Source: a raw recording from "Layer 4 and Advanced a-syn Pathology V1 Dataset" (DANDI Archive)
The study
Alpha-synuclein preformed fibrils, which seed Lewy-like aggregates, were injected into mouse primary visual cortex (V1). Neuronal calcium was imaged there in vivo, in layer 4 (Scnn1a-Cre:GCaMP8s mice, 3-6 months after injection) and at an advanced stage of pathology (Thy1-jRGECO1a mice).

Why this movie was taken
It is one of many runs collected to follow V1 activity after injection, not chosen for its content. It shows live mouse 1778 at 6 months; whether it received fibrils or was a control is not stated. The run is labelled DG, read as drifting gratings; stimulus times are not stored. Left: two-photon fluorescence of GCaMP8s, mainly in layer 4 excitatory neurons, brighter when they fire; it does not label aggregates. Right: dF/F of the same field against each pixel's 30th percentile, black 0% to white +99%; fine speckle is noise and embossed edges are motion. Raw frames 862-1461 of 1500 (10 Hz) were averaged in fours: 150 frames, 0.4 s apart, 0-59.6 s from clip start. Averaging blurs fast events. Frames were rigidly aligned and smoothed, with fixed contrast; bleaching is uncorrected. Scale is not recorded, and the picture may be rotated or mirrored.

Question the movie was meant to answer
Which cells, if any, change in calcium signal during the run, when, and are changes shared or separate?

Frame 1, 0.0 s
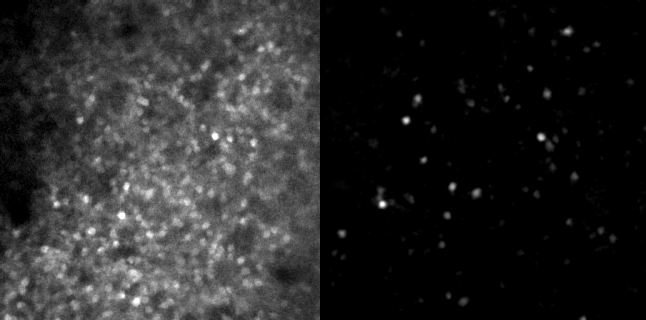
This is layer 4 of mouse primary visual cortex, where densely packed excitatory neurons receive visual input from the thalamus, amplify it through local connections and pass it mainly to layer 2/3, while inhibitory neurons, not targeted by this label, keep firing sparse. When a neuron spikes, calcium enters through voltage-gated channels and binds GCaMP8s, so its soma brightens and then fades as calcium is cleared. Drifting gratings normally recruit different subsets according to orientation and receptive-field position. Alpha-synuclein fibrils can template misfolding of the native presynaptic protein, which could disturb transmission and excitability; the run asks how the neurons fire, but aggregates are invisible and this mouse's treatment is unknown.

At the start, activity is sparse and distributed: a few dozen scattered somata stand above their own baselines, a handful strongly, while most labelled neurons stay near theirs. Active cells often have quiet neighbours, which argues against a field-wide calcium wave at this moment. Resting brightness alone does not report firing, since it also reflects indicator expression, but one of the brightest somata, right of centre, is also strongly elevated in dF/F. The dark patches are probably vessels or poorly labelled tissue. Whether a grating is on, or these cells began firing together, one frame cannot say.

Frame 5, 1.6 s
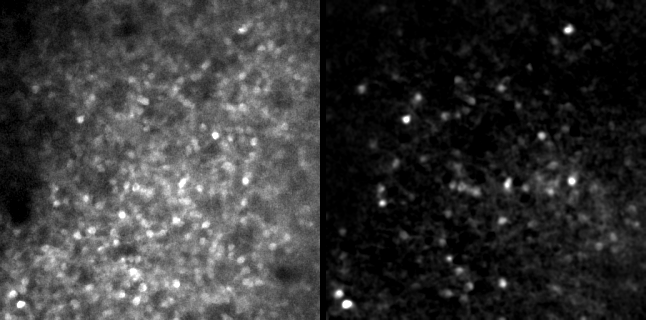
Layer 4 is shifting from one active subset to another, while a broader, weaker calcium rise spreads across the right and lower parts of the field. Recruitment is staggered: a pair of somata at the lower-left corner climbs from near baseline to among the strongest responders by 1.2 s, the upper-right soma builds to 1.2 s, and two cells near and right of centre brighten mainly at 1.2-1.6 s. Meanwhile some initially active neurons weaken, including the strong one at left, which loses about a quarter of its signal, although another active cell in the upper left strengthens. GCaMP8s signal normally decays within about a second (half-decay about 200 ms in mouse brain, PMC10060165), so that persistence suggests continued spiking.

The haze between somata, growing since 0.4 s, is probably neuropil: calcium in many labelled dendrites and axons, plus out-of-focus cells. Shared drive, from a grating or an arousal change, could raise it while only well-driven neurons respond strongly. A small focal shift could contribute, but would not easily explain the separate, sequential somatic rises.

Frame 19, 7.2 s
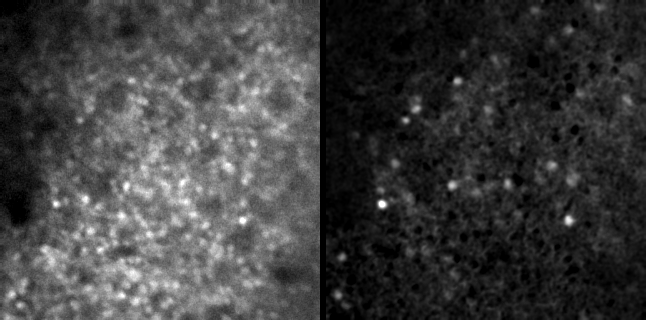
Layer 4 keeps passing activity between small, differently timed subsets instead of firing together. The neurons right of centre fade by 3.6 s, along with the earlier diffuse rise, while an upper-central soma climbs and stays high until 6.4 s. The lower-left pair and the upper-right soma decline more slowly, and the persistent upper-left cell peaks near 4.0 s and stays strong to about 6 s, which implies continued spiking. An elongated cell near the centre falls, then peaks again at 5.2 s, so at least one neuron is recruited repeatedly. The left soma is recruited again too, climbing from about 5 s while cells are still sharp. Changing grating directions could produce such turnover, as could spontaneous or behaviour-linked input.

At 7.2 s most somata blur and the haze spreads, with round dark spots where cells drop below baseline. This probably reflects tissue moving out of the focal plane, perhaps as the mouse moved, so neither the broad rise nor the sudden dimming can be read as network activity. The left soma's rise began before the blur, so renewed firing there is convincing; the right-of-centre soma jumps only at 7.2 s, so its renewed firing is less certain.

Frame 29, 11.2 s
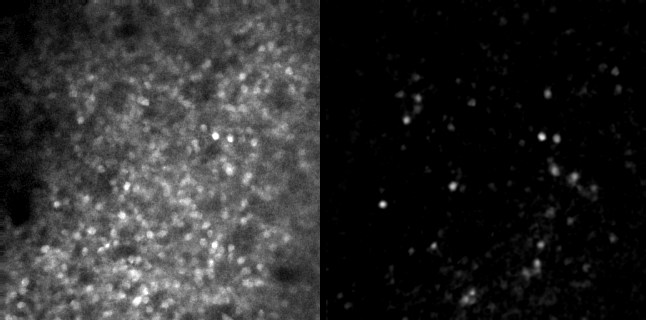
Layer 4 recruits another subset, again in sequence, while the cells active before it fade. A soma just left of centre, not the elongated cell that re-peaked at 5.2 s, climbs to a plateau by 8.0 s and holds it past 10 s. A lower-left soma rises abruptly to 8.0 s, falls to about two thirds by 9.2 s and is weak only later. A right-of-centre neuron builds to a peak near 9.2 s, when two adjacent somata above it, dim at 8.4 s, become strongly active together, and the upper-left cell climbs again. The pair's close timing suggests shared input, perhaps similar tuning, but does not show that they are connected. The pair remains elevated to 11.2 s, the right-hand cell weakening more, which implies continued spiking.

The diffuse rise lasts to 10.4 s, with somata blurring in bouts, and is gone by 11.2 s together with most of the round dark spots. This supports a focal shift that largely reversed, possibly with added neuropil activity from movement-linked arousal. The pair and the left soma still stand out afterwards, so their elevation is probably real firing.

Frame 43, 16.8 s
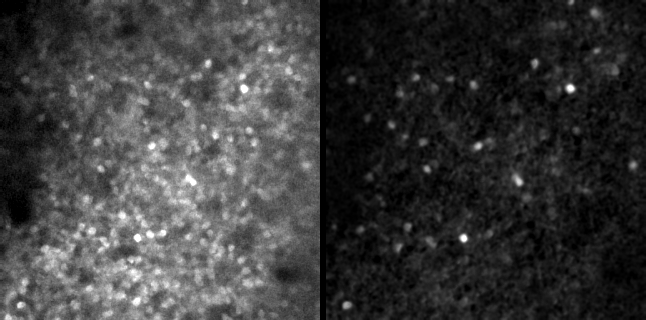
Layer 4 replaces most of its active subset within about two seconds and nearly all of it by 16 s, again by staggered recruitment. The right-of-centre pair and the left soma are already weakening at 12.0 s and are near baseline by the end, consistent with firing slowing and calcium being cleared. By 13.2 s a central soma and several upper-field cells have risen. A lower-central soma and an elongated central profile, perhaps two touching cells, become prominent at 14.8 s. The lower-central cell weakens at 16.0 s, while a soma to the left of centre holds its signal; the lower-central cell then becomes one of the two strongest at 16.8 s, alongside an upper-right soma that has been rising since about 13 s. This probably reflects a new burst of spikes.

The whole field also dims at 14.0 and 16.0 s and brightens at 14.8 and 16.8 s. Shared neuropil input could do this, but so could small focal or illumination changes, so part of the somatic flicker may be common. The differing time courses still favour separate firing, whether driven by gratings or not.

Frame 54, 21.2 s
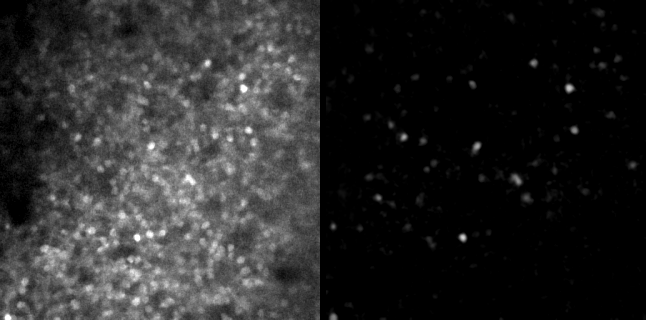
Layer 4 now largely keeps its active subset instead of replacing it, and adds only a few neurons. The lower-central, upper-right and central somata and the elongated central profile are strong at 17.6 s, weaken by 19.2-19.6 s, partly recover at 20.4 s and still stand out at 21.2 s. Holding calcium up this long implies repeated spiking, probably from lasting shared drive or slow spontaneous activity. Their common dip need not be a pause in firing, because the embossed texture at 19.2 s points to tissue motion.

Recruitment remains selective: a left-of-centre soma emerges by 19.2 s and is strong at 20.4 s, a right-hand soma builds gradually, and the lower-left soma fades while a neighbour nearer the corner rises at 20.4 s.

At 21.2 s the background falls below baseline while these cells stay elevated. Less neuropil input could explain that, but a focal or illumination change could too.

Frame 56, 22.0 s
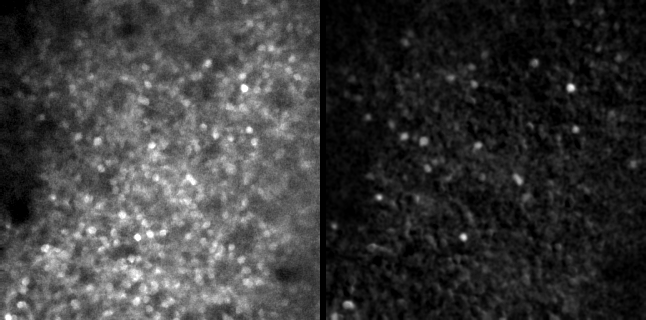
Layer 4 keeps its sustained subset active while adding a few neurons, mainly on the left. The upper-right and lower-central somata and the elongated central profile stay well above baseline, so these cells have probably kept spiking; the central soma weakens by 22.0 s, perhaps as its firing slows and calcium is cleared.

Recruitment is again cell by cell. A soma just right of the left-of-centre cell is weak at 21.2 s and draws level with it by 22.0 s, a dimmer neighbour below also rises, and a soma further left strengthens. Near the lower-left corner, a cell that is faint at 21.6 s becomes clear at 22.0 s. Neighbours rising close together could share input, but separate spontaneous firing fits too.

The background recovers from its dip, first on the left and then everywhere, as embossing marks tissue motion. The dip was therefore brief. Somata stayed sharp and in place while it lasted, so less neuropil input or a dip in illumination explains it better than a change of position.

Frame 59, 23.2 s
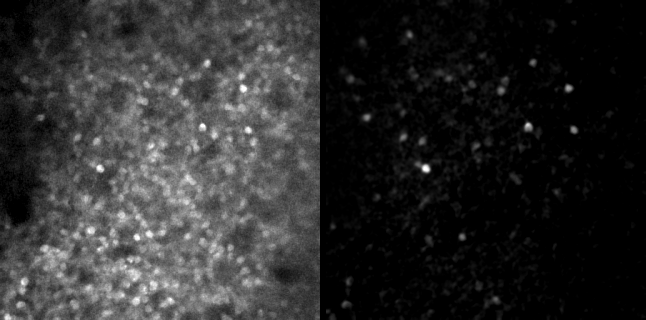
Layer 4 begins to turn over its active subset again, with one neuron firing abruptly while others build or fall away. The dim left-of-centre soma noted below its two active neighbours jumps to the field's strongest response by 22.4 s and holds it to 23.2 s. That abrupt rise suggests a burst of spikes, and the hold suggests continued firing. A soma to the upper right of centre also starts by 22.4 s but builds more slowly to 23.2 s, and a pair above it emerges over the same period. Their onsets fall within one 0.4 s frame, so a common trigger cannot be excluded, but their different climbs mean they did not fire alike afterwards.

The elongated central profile fades from 22.4 s, and the lower-central soma weakens by 22.8 s, consistent with slowing spiking. The long-active upper-right soma holds its level relative to its surroundings.

At 23.2 s the background falls below baseline again, so late dimming of individual cells may be partly common, from focus, illumination or reduced neuropil input. The upper-right-of-centre soma rises against that drop, making its recruitment convincing.

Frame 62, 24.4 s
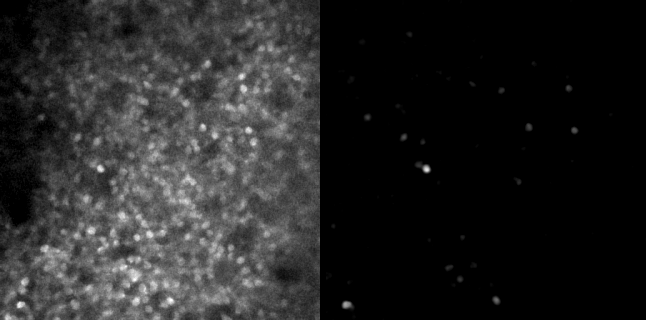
Layer 4 narrows to a few strongly active neurons, as one cell keeps firing and another is recruited far from it. The left-of-centre soma stays the strongest throughout, about two seconds after its abrupt onset. That is longer than a single brief burst should last with GCaMP8s, so it has probably kept spiking. A soma at the lower-left corner, faint at 23.2 s, rises at 23.6 s and is the second strongest from 24.0 s, while a cell near the lower edge, right of centre, climbs more modestly alongside it. The similar timing could reflect shared input, but coincidence fits too.

The recently recruited upper-right-of-centre soma and the upper-right soma weaken, consistent with slowing spiking and calcium clearance. Some of this loss may be common, because the background falls well below baseline across the field by 24.4 s. Somata remain sharp, so reduced neuropil activity or an illumination change is possible, though a small focal shift cannot be excluded.

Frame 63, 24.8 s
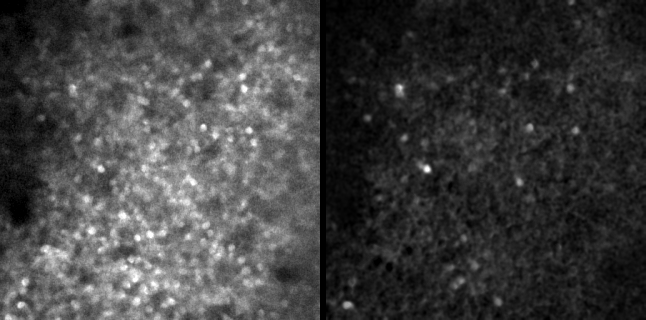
Layer 4 adds another neuron abruptly as a broad calcium rise spreads between the cells. An upper-left soma, undetectable above baseline at 24.4 s, is among the strongest responders 0.4 s later and stands out newly in the raw fluorescence too. That speed fits a burst of spikes; its elongated shape may mean two touching cells. A soma right of centre strengthens more modestly. The left-of-centre neuron is still strongest, but it gains less than the tissue around it, so its spiking has probably begun to slow, while the lower-left corner soma and the lower-edge cell weaken together, consistent with less firing and calcium clearance.

The background jumps from well below baseline to above it across the whole field. The same cells remain in place and recognisable, and the faint round spots in the lower left are cells that rise less than the haze around them rather than falling below baseline. That fits a rise in neuropil calcium around quiet somata, or an illumination change, better than a focal shift like the one near 7-10 s, and makes the upper-left cell's rise convincing as firing.

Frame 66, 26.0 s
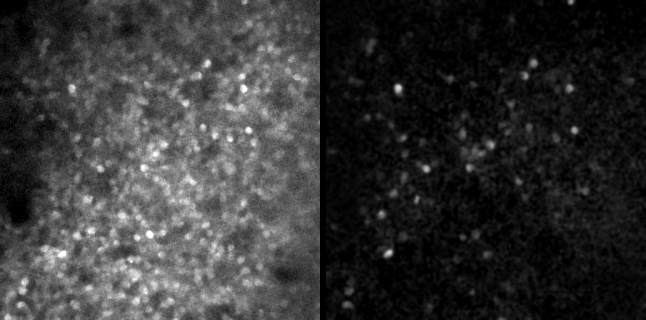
Layer 4 now recruits many neurons close together in time, including a local cluster near the centre, instead of adding them one by one. Several central somata and the haze between them rise by 25.2 s, sharpen and peak at 25.6 s, then partly fade. Because this rise is confined to one patch, it is probably local firing plus neuropil calcium, perhaps from shared thalamic or recurrent input, and a uniform focal shift explains it poorly. A scattered string of left-hand somata rises over the same period, so the recruitment reaches beyond the patch, while many cells between stay quiet.

Timing still differs: an upper-central pair strengthens mainly by 25.6 s, and a lower-left soma climbs from 25.2 s and remains strong at 26.0 s. The upper-left cell peaks at 25.2 s as a compact soma and stays high, which supports real spiking over a passing focal change. The left-of-centre neuron continues to decline.

By 26.0 s the background drops again, so part of the late fading may be common.

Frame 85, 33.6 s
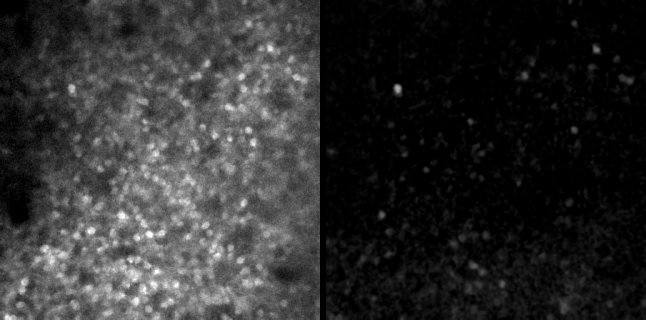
Layer 4 lets its broad recruitment subside and returns to a few persistent or re-firing neurons. The central cluster weakens gradually and is nearly at baseline by 33.6 s, as expected when shared drive wanes. The left-of-centre soma that had just declined brightens again abruptly at 27.2 s, stays strong to about 31 s and then fades; so long a plateau implies renewed, repeated spiking.

The upper-left neuron fades steadily from 29.6 s to a minimum at 31.6 s. The field dips at 30.8-31.2 s too, but has already recovered by 31.6 s, so this cell probably paused or slowed its firing while calcium cleared. Its rebound by 32.4 s is then a second bout, and it dominates at 33.6 s while the background around it is low. A soma near the upper-right corner, weakly active from 27.2 s, rises abruptly at 31.6 s and peaks near 32.0-32.4 s, with a right-edge profile also elevated.

Embossing at 27.2 and 32.4 s marks motion. The final haze is confined to the lower field, so it could be regional neuropil activity or uneven focus.

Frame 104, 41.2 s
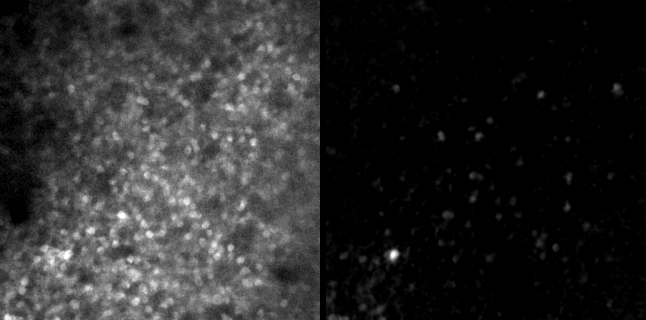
Layer 4 passes from a near-quiet state into a new, staggered round of recruitment that spreads from the upper and central field to the right, and ends with one strongly active neuron far away. The long-active upper-left neuron weakens by 34.8 s and is only faintly elevated by 41.2 s, apart from a partial rebound at 36.4-38.4 s. At 36.0 s only a few somata stay above baseline, but the whole field dims then, so this is not clearly a network silence.

From 36.4 s a soma left of centre in the upper field rises to become the strongest by 37.2-37.6 s, with two upper right-of-centre cells active and a few somata along the lower-left edge joining at 37.2 s. Two central somata become prominent at 38.8 s, and right-hand cells and a lower-right pair by 40.0 s. Many remain modestly elevated at 41.2 s against a dark background, supporting real firing, perhaps from shared visual or recurrent drive.

The lower-left soma, weak at 40.4 s, jumps to dominate by 40.8 s, probably through a spike burst. The diffuse rises at 37.6 and 40.0 s could be neuropil activity or small focal or illumination changes.

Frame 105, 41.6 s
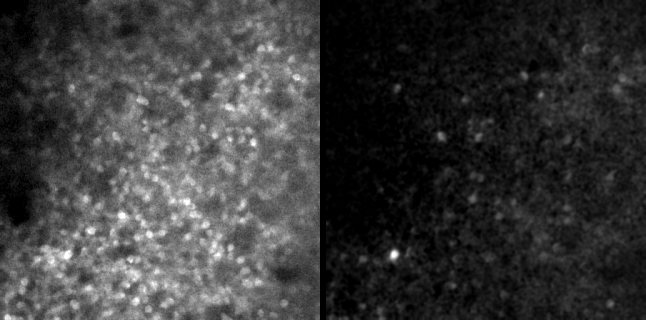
Layer 4 keeps its strongest neuron active while the right-hand cells lose prominence and a weak, diffuse calcium signal rises around them. The lower-left soma is still by far the strongest, so its high calcium outlasts the onset; continued spiking or slow clearance after a burst would both fit. The left-of-centre soma in the upper field also holds.

The two somata stacked on the right and the upper-right soma fade even though the background is rising, so their spiking has probably slowed and calcium is being cleared. A few others emerge modestly: one in the upper field right of centre, one beside the fading upper-right soma and one near the lower-right corner.

The haze is stronger on the right than on the left, which a uniform illumination change would not explain well. It could be neuropil calcium from shared input, but similar brief rises have come and gone, and an uneven focal shift remains possible.

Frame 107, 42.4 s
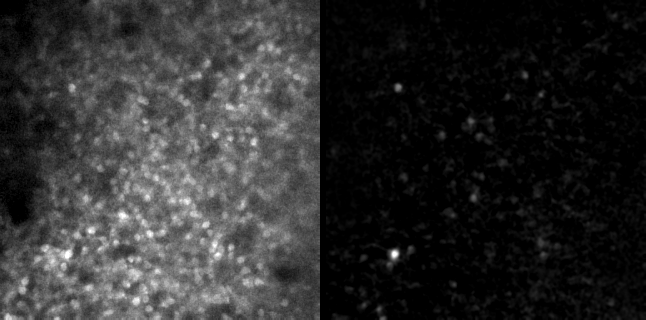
Layer 4 contracts again to a sparse subset, in which one neuron stays strongly active and a few others are recruited as the weak, diffuse rise disappears. The lower-left soma remains by far the strongest, now more than a second after it came to dominate, which makes continued spiking more likely than slow clearance after a single brief burst. An upper-left soma, modest at 41.6 s, strengthens by 42.0 s and holds while the background falls, so its firing has probably increased. A central soma also emerges at 42.0 s, just as the left-of-centre soma to its left weakens, and a faint neighbour appears beside the lower-left cell.

The right-hand haze is largely gone by 42.0 s and the whole field is below baseline at 42.4 s. Fading neuropil calcium could explain this, but embossing in the upper right marks motion, so a positional change may contribute. The dimming of right-hand cells therefore cannot be read simply as silence.

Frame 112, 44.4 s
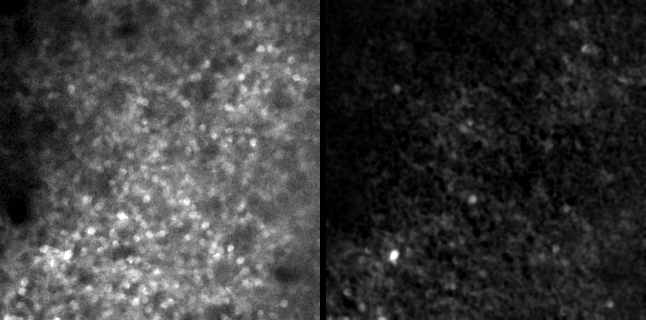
Layer 4 falls to its quietest-looking state so far, yet the lower-left soma and the central soma stay above baseline throughout. The lower-left neuron dims to 43.6 s and is bright again by 44.4 s, in step with the background, so its firing need not have paused. High calcium more than three seconds after it came to dominate strengthens the case for repeated spiking. A soma touching it below is clearest at 42.8 s, against the falling background, then fades, so it was probably recruited only briefly.

The upper-left soma ends weaker than at 42.4 s although the background is now higher, consistent with slowing spikes and calcium clearance.

Somata stay fairly sharp as the whole field dims, so less neuropil calcium or lower illumination is at least as likely as defocus. The abrupt diffuse rise at 44.4 s, strongest on the right and in the lower field, could be renewed shared input; an upper-right soma and one near the lower-right corner stand slightly above it.

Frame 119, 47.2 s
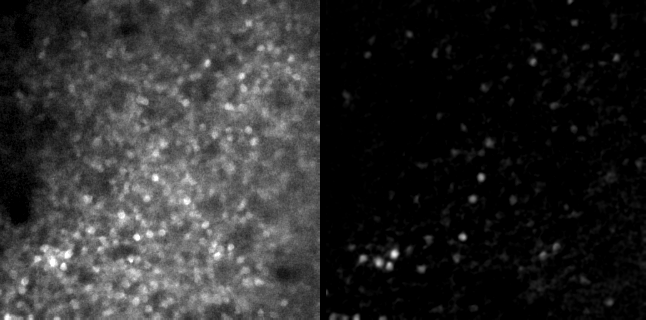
Layer 4 recruits a local group around its long-active lower-left neuron, plus scattered cells elsewhere, again in sequence. The neighbour on its lower-left side rises from 44.8 s and stays elevated. A soma to its lower right appears by 45.2 s, peaks at 45.6 s and fades. The soma touching it below, probably the one briefly active at 42.8 s, emerges by 46.4 s and strengthens to 47.2 s. Shared local or thalamic input could favour such a cluster, but the staggered onsets argue against one synchronous volley.

Further away, a lower-central soma rises by 45.6 s and holds, and another central soma is clear by 46.4 s. Several upper-field cells and some at the lower-left edge join too.

The haze and embossing have largely gone by 46.4 s, and the background then falls below baseline. Cells that hold or brighten against this drop are probably spiking. The original lower-left soma dims only as much as the field around it, so its long firing episode probably continues while its lower neighbour grows.

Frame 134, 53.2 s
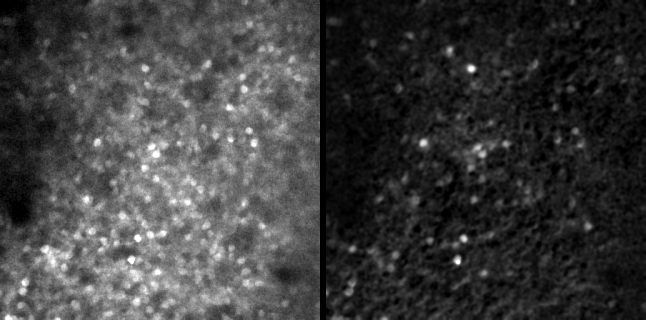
Layer 4 winds down its lower-left group and hands activity to central and upper neurons, again in steps. The original lower-left soma begins to lose ground at 47.6-48.0 s but outlasts the neighbour touching it below; it and its lower-left neighbour fade gradually to weak signals by 52.0-53.2 s. A central soma peaks near 49.2 s and declines slowly, while a cell left of it jumps at 49.6 s and loses half its signal in about a second, as a brief burst should.

At 51.2-51.6 s, several cells turn on close together: the lower-central soma re-brightens, a left-of-centre soma becomes one of the strongest in the field, and a soma further left builds alongside them. A neighbour below the lower-central cell climbs to join the strongest by 53.2 s. An upper-field soma rises abruptly after 52.4 s, as a small central cluster strengthens with local haze. Shared thalamic or recurrent input could recruit that patch.

Background dips at 49.2 and 52.0 s make individual dimming uncertain, and embossing at 53.2 s marks motion, but that poorly explains the isolated, strong somatic rises.

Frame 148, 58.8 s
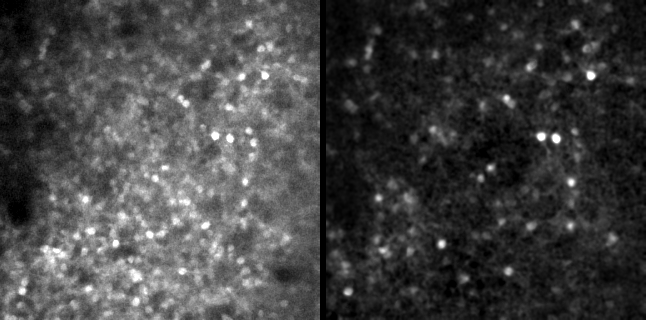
Layer 4 replaces its central and upper subset with a right-hand one, recruited in steps. The central cluster is faint by 55.2 s and the upper-field soma by 56.0 s, consistent with slowing spikes and calcium clearance, while a central soma just below the cluster brightens by 55.2 s, holds beyond 56.8 s and is joined at 57.2 s by a neighbour at its upper right, which then overtakes it.

Three nearby right-of-centre somata overlap but peak in turn: the rightmost is strongest around 56.0-56.8 s, the middle one dims and re-brightens, and the leftmost appears by 58.0 s. By 58.8 s the latter two are among the field's strongest responders, matched by an upper-right soma. They are the same pair that came on together at 9.2 s, so they probably share input, but this time they start over two seconds apart, which argues against a fixed common volley. An upper-central pair appears abruptly at 56.8 s and persists.

A lower-left group jumps at 54.4 s, stays high to 56.8 s and fades slowly, while the soma nearer the corner stays active, implying continued spiking. Embossing at 56.0 s marks motion, but these opposing changes between sharp cells favour separate firing. No stimulus link can be established from these cells.

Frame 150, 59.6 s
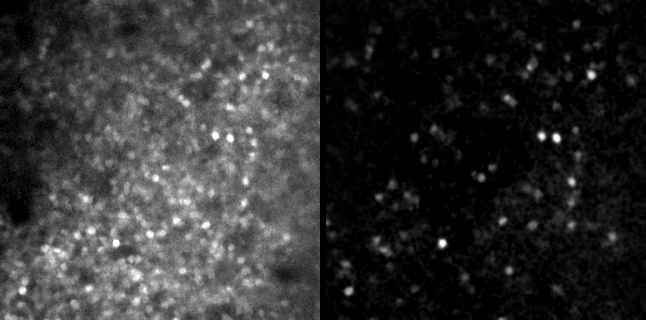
Layer 4 ends the clip with its active subset largely held, as a few neurons strengthen while the background falls below baseline. A lower-field soma left of centre brightens by 59.2 s and matches the strongest responders at 59.6 s despite that drop, so it is probably still spiking. A cell left of the central cluster strengthens sharply at 59.2 s, and a soma right of centre in the lower field holds its recent rise. The right-of-centre pair stays strong, and the upper-right soma dims less than its surroundings. In the central couple, the upper-right neighbour fades while its partner holds, a difference that common dimming does not explain. Somata stay sharp, so less neuropil input or lower illumination is likelier than a large focal loss.

Across the clip, many neurons change their calcium signal in overlapping, staggered episodes, with occasional local groups. The field-wide signal also carries a weak 4.0 s rhythm, averaging about 7% from trough to peak. It has nearly the same timing in another grating run of this mouse and in one from mouse 1085, and is absent from this mouse's earlier spontaneous run, so part of the shared signal is probably locked to the stimulus. Two other mice's grating runs lack it, and few somata follow it. No effect of alpha-synuclein can be inferred.

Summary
Layer 4 excitatory neurons of V1 receive thalamic input, amplify it through recurrent connections and relay it mainly to layer 2/3. Spiking raises their calcium, so GCaMP8s brightens selected somata. Over 59.6 s, activity stayed sparse and passed between overlapping subsets. Scattered cells active at 0 s were joined or replaced by others from 1.6 s, and nearly the whole active subset changed between 12 and 16.8 s. A more stable group, including upper-right and lower-central cells, persisted to about 22 s. A central patch with local haze rose at 25.2-26.0 s, then subsided. An upper-left neuron appeared at 24.8 s and fired in two bouts to 33.6 s. After a dim period near 36 s, recruitment spread again, and one lower-left soma dominated from 40.8 s until about 48 s, joined by neighbours. Central and upper cells followed by 53.2 s, then right-hand cells by 58.8 s, when activity was about as widespread as at any time in the clip. Sustained signals probably reflect repeated spiking. Tissue motion and field-wide fluctuations recurred throughout, with the clearest focal shift near 7-11 s.

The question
The movie answers this partly. Many individual neurons clearly change, mostly in separate but overlapping episodes. At 21.2 s, upper-right, lower-central and central cells stand out while the background is low; at 42.4 s, one lower-left soma dominates; by 59.6 s, a right-of-centre pair and a lower-field cell lead. Some changes are shared: the central patch at 25.2-26.0 s and the lower-left group at 44.8-47.2 s, though timing within each group differs. Field-wide rises and dips are partly ambiguous, because motion, focus, illumination and neuropil can all contribute, but they carry a weak 4.0 s rhythm with nearly the same timing as in another grating run of this mouse and one of mouse 1085. The rhythm is missing from this mouse's spontaneous run, and also from grating runs of two other mice, so stimulus drive of the shared signal is probable but not proven. Averaging limits onset timing, and neither single-cell tuning nor treatment effects can be judged.

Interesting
1. Some neurons hold calcium high for seconds, such as the upper-left cell (24.8-33.6 s, with a pause near 31.6 s that outlasts the field-wide dip) and the lower-left soma (40.8-48.0 s). This could mean sustained spiking or altered calcium handling. One central cell at 49.6 s lost half its signal in about a second, so slow clearance is not general. Cell-attached recording with imaging, in fibril and control mice, would separate these.

2. Nearby neurons sometimes become active together but peak in turn, as in the lower-left group (44.8-47.2 s) and right-of-centre trio (56.0-58.8 s). Shared input or local recurrence could explain this, but chance could too; outside the focal shift near 8-11 s, no moment had more onsets than shuffled timing would give. Neuropil-corrected correlations against distance, with stimulus times, would test it.

3. The same right-of-centre pair is active at 9.2 s, starting together, and again at 58.8 s, starting over two seconds apart, and the upper-left cell is active again at 42.4 s. Repeated tuning-matched stimulation or spontaneous re-firing could explain this. I am fairly sure of the recurrence, since the positions match, but not its cause. Aligning full-run traces to grating, running and pupil records would test it and the 4 s rhythm.

